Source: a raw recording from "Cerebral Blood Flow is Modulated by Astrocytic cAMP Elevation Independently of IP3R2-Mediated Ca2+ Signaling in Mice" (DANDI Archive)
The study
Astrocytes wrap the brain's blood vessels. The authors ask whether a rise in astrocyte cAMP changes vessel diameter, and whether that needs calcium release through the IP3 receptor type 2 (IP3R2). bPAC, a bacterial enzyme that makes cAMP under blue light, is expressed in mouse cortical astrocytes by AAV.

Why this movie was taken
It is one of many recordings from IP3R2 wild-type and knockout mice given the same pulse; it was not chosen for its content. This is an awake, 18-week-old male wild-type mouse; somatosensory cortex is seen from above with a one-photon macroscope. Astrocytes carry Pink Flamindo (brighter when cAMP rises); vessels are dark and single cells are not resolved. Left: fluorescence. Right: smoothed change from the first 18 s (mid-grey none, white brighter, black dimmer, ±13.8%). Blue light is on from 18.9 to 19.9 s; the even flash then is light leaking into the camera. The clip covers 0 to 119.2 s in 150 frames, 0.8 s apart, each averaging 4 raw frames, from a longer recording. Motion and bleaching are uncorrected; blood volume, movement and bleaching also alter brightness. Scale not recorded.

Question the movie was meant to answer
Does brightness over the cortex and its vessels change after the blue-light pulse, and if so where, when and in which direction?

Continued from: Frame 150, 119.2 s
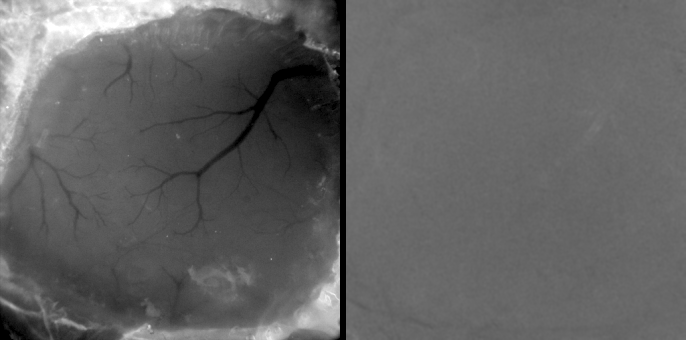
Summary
Astrocytes surround cortical vessels with endfeet, so their cAMP could influence vessel tone. Here blue light drives bPAC to make cAMP, and Pink Flamindo reports it. Before the pulse, tissue dimmed slowly while vessels fluctuated. Leaked light hid the response at 19.2 s. By 20.8 s the cortex stayed raised while the non-cortical rim had nearly recovered, and tissue signal rose about one point further at 21.6 s, as expected if bPAC kept working after the light. It peaked near 25.6 to 27.2 s, at about 14.5% in the focus between the left and central trees and 8% in upper cortex, then declined slowly from about 34 s. The focus faded in place, falling to half by about 60 s; a broad area below the central trunk lasted at least as long, and the last spot merged with its surroundings near 99 s. Phosphodiesterase breakdown probably explains much of this, with bleaching or illumination drift contributing. Vessels brightened at 20.8 s, darkened against tissue at 22.4 to 24.0 s, and mostly recovered by about 25 s. Later they brightened briefly, most at 62.4 and 85.6 s, with no sustained change.

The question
The movie answers this partly. Cortical brightness clearly rises after the pulse: 20.8 to 27.2 s show it outlasting leaked light, strongest between the left and central trees, and 55.2, 69.6 and 96.0 s show its slow loss. A cAMP rise is the likeliest cause; Pink Flamindo alone brightened little under blue light in cultured cells (PMC5544736), but no bPAC-free recording is available here. Vessels brighten at 20.8 s and then, at 23.2 s, the central tree gains about 10 to 18% contrast, beyond resting swings. More absorbing blood is likely, but calibre of the lower trunk and branches rises by no more than about 2%, so neither constriction nor dilation is shown. The later brightenings resemble that at 0.0 s. Blue light alone dilates arterioles in naive mice (PMC5290324), so the cause is open, and one wild-type recording cannot test IP3R2.

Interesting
1. Vessels respond in two directions within 4 s of the pulse (20.8 and 23.2 s). Similar darkening appears in a second recording of this mouse and in another wild-type, and is weak or absent in a third wild-type and two knockouts, but it tends to be clearer where the sensor signal is larger. Confidence in the timing is moderate, in the cause low. Light-only controls and labelled plasma would help.

2. Loss of tissue signal is uneven: by 55.2 s the focus keeps about 64% of its plateau but upper cortex 41%. Saturated phosphodiesterases, a saturated sensor or faster regional breakdown could cause this, and baseline drift exaggerates it. Dose series and phosphodiesterase inhibition would separate these.

3. The brightenings at 62.4 and 85.6 s cut vessel contrast by up to about 30% without widening branches or blunting fixed texture, so defocus and uniform stray light fit poorly. Arousal or pressure on surface vessels is possible. Pupil and movement recording would test this. Staggered onset at 97.6 to 98.4 s also suggests local vasomotion.

4. The late signal falls about 2.5% below baseline, and the non-cortical rim falls similarly. That favours bleaching or illumination drift over cAMP below rest, with moderate confidence. No-pulse recordings and a reference channel would show how much drift shortens the apparent cAMP decay.

